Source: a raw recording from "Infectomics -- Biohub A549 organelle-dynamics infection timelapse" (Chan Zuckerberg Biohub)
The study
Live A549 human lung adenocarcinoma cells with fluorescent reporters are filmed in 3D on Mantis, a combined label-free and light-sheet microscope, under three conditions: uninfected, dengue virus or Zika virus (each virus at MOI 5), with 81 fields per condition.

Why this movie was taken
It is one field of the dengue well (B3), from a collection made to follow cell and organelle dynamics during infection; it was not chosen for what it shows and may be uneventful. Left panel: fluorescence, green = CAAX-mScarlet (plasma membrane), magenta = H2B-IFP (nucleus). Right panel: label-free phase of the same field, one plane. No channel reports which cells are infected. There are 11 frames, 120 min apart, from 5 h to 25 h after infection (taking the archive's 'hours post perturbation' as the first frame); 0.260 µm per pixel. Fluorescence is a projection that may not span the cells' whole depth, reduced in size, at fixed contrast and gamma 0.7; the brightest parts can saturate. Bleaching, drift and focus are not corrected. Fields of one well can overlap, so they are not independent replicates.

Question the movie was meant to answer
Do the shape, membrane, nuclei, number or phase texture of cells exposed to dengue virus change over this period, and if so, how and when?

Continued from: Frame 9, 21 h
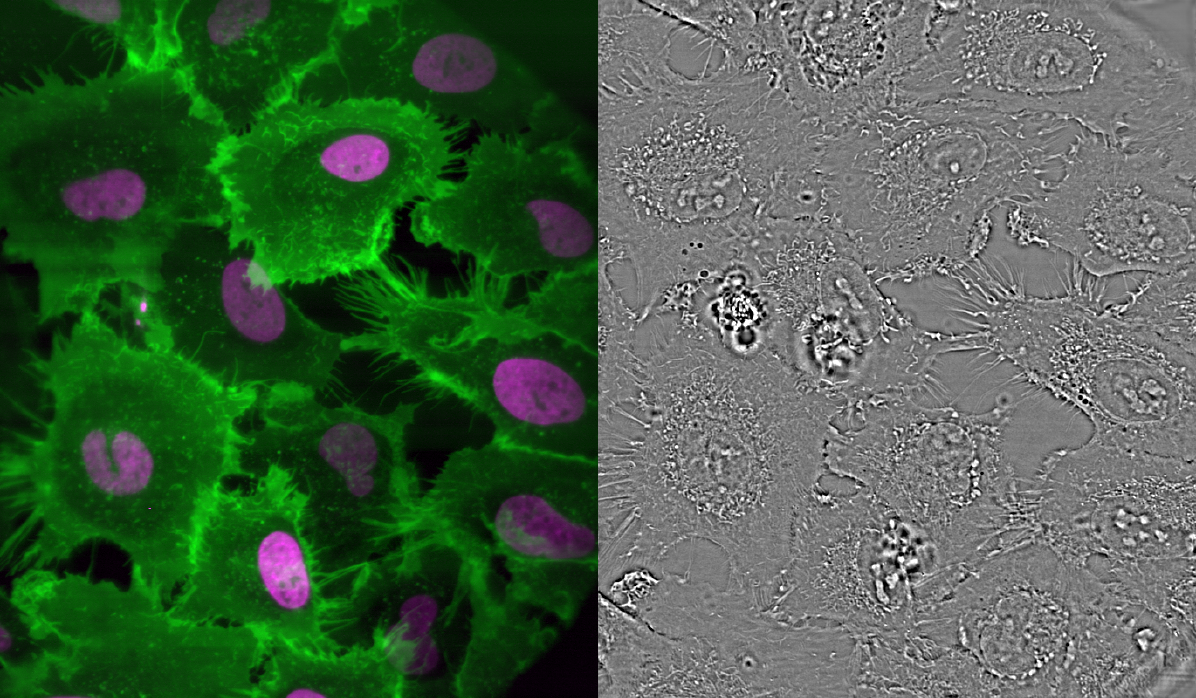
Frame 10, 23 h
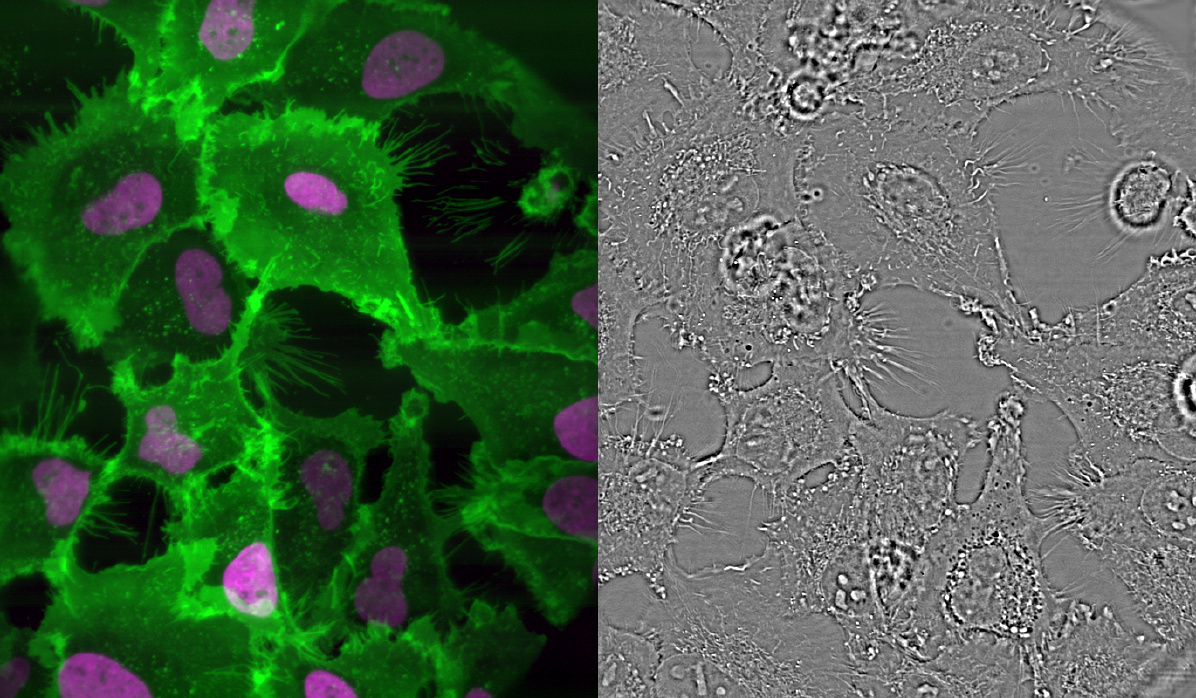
The cell with the cleft nucleus on the lower left has probably divided. Where one spread cell with one nucleus lay at 21 h, there are now two smaller cells whose lobed nuclei sit about 30 µm apart, joined by a taut phase-bright strand with a faint spot of H2B in it. This looks like sisters with a cytokinetic bridge that still holds some chromatin. The division itself fell between frames, and a neighbour crawling in is less likely. Their lobed shape may be left over from an imperfect exit from mitosis rather than pressed in by viral membranes.

Elsewhere the layer is losing cohesion as contraction outpaces spreading. The spread cell to the right of the upper cell is gone from its place; a refractile sphere about 16 µm across now sits to that side, with CAAX-lined fibres left across the bare substrate. It is probably the same cell, rounded fast enough to leave its adhesions behind. Only a small, faint, broken H2B patch shows inside its CAAX shell, which could be dying chromatin or the bottom of a raised nucleus, so death and temporary rounding both remain open.

The upper cell has smooth, concave edges between anchored corners, typical of actomyosin tension, and the central cell has pulled back from a fan of fibres. The central nucleus has acquired a notch, and two below remain bilobed; around one of these, phase now shows a ring of round vesicles.

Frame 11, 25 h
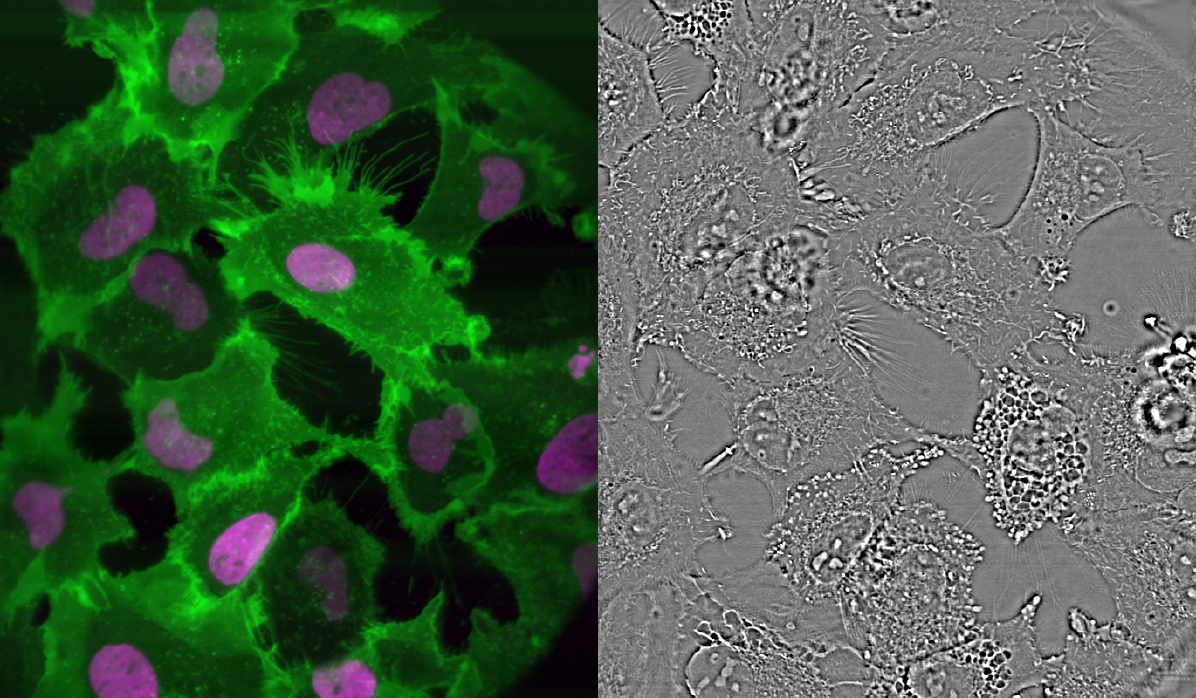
At the end of the movie, death and recovery of spread shape occur side by side, and some surviving cells look vacuolated. At the right edge, a blebbing body now contains small, bright H2B fragments, the clearest sign of apoptotic chromatin condensation there. Beside the upper cell, a flat cell with one notched nucleus occupies much of the space where the sphere sat at 23 h: that cell may have re-spread, or a neighbour moved in.

The probable sisters on the lower left have moved to about 40 µm apart, and a thin, beaded H2B thread now stretches between their lobed nuclei. It is a chromatin bridge, which supports a recent division with incompletely separated chromosomes; such bridges can pull nuclei out of shape.

The upper cell has slid toward the lower right, trailing fibres, while its nucleus has become a broader, smoother oval. A bilobed-nucleus cell below has probably crawled up its earlier process, leaving fibres behind it; the vesicles that ringed its nucleus at 23 h now pack its cytoplasm. Similar vesicles appear in a few other cells. Swollen endomembranes, lipid droplets or stress are possible.

Lobed nuclei persist beside smooth ones. Late change is real but uneven. Three uninfected fields showed no cell packed in this way at 25 h, whereas two other dengue fields did, so the vesicles are the best candidate for a virus effect, although no channel reports infection.

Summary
A549 cells build a shifting layer by balancing actin-driven spreading and adhesion against actomyosin contraction. Dengue replicates on ER membranes, so its direct activity is not seen here.

At 5 h the cells were sparse and motile, and some pairs looked like recent daughters. By 7–11 h they had flattened into broad contacts, with mostly smooth, oval nuclei, although one dim nucleus was already bilobed at 7 h. Migration kept closing the gaps through 17 h. One shrunken cell broke down between 5 and 9 h. An elongated cell retracted its tail from 11 h, rounded at 13 h and looked dead by 15 h.

From 19 h the balance shifted towards contraction. Blebbing bodies appeared at the right edge, and an elongated cell had probably undergone apoptosis by 21 h, leaving H2B fragments. Between 21 and 23 h the cleft-nucleus cell probably divided, leaving two lobed nuclei joined by a chromatin thread. Gaps crossed by retraction fibres widened at 21–25 h, more nuclei became lobed, and vesicles seen round one nucleus at 23 h packed several cells at 25 h. Even then, many cells remained attached and mobile.

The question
The movie partly answers it. Bare substrate fell from about a quarter of the field at 5 h to about 2% at 17–19 h, then rose to roughly 7% at 25 h. Two of three uninfected fields closed to about 1% and stayed closed; the third kept one lasting gap. Phase texture became vesicular, from 23 h in one cell and in several at 25 h; two other dengue fields also held packed cells at 25 h, while the three uninfected fields did not. Lobed nuclei rose here, to about six of eleven whole nuclei at 25 h, but the other dengue fields were no more lobed than the uninfected ones, so this is not a consistent dengue effect. Nuclei in view changed little here, about 14 to 16, whereas one uninfected field nearly doubled; cells cross the edges, so this is only suggestive. A few cells died and one probably divided. The well difference is one well against one, without an infection readout, so gap reopening and vesicles are candidate dengue effects, not proven ones.

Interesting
1. Several cells are packed with large, round vesicles at 25 h, most clearly the bilobed-nucleus cell right of centre, where they ringed the nucleus at 23 h. These could be swollen ER or endosomes, or lipid droplets. I am confident of the texture, not its identity. Label ER, LAMP1 and neutral lipid, then stain dengue NS3 or dsRNA in the same cells and compare with uninfected wells.

2. The lower-left nucleus was a horseshoe at 17 h, notched at 19 h and deeply cleft at 21 h, then two lobed nuclei joined by a chromatin thread at 23–25 h. Zika bends nuclei around its replication compartment by 24 h, but dengue's matures nearer 48 h in astrocytoma cells (PMC8699624), so ordinary lobing and missegregation are good alternatives. An uninfected field also shows two nuclei joined by an H2B thread. Confidence is good for the bridge, moderate for the division, low for cause. Film full-depth H2B and lamin every few minutes with ER and tubulin labels, and score bridges in infected and uninfected wells.

3. An apoptotic clump stayed on living neighbours from 7 h to at least 23 h, moving with one of them. Clearance may be slow, with the remains adhering rather than being engulfed. Confidence is moderate for persistence, low for mechanism. Test with annexin V, a pH-sensitive corpse dye and finer 3D sampling.

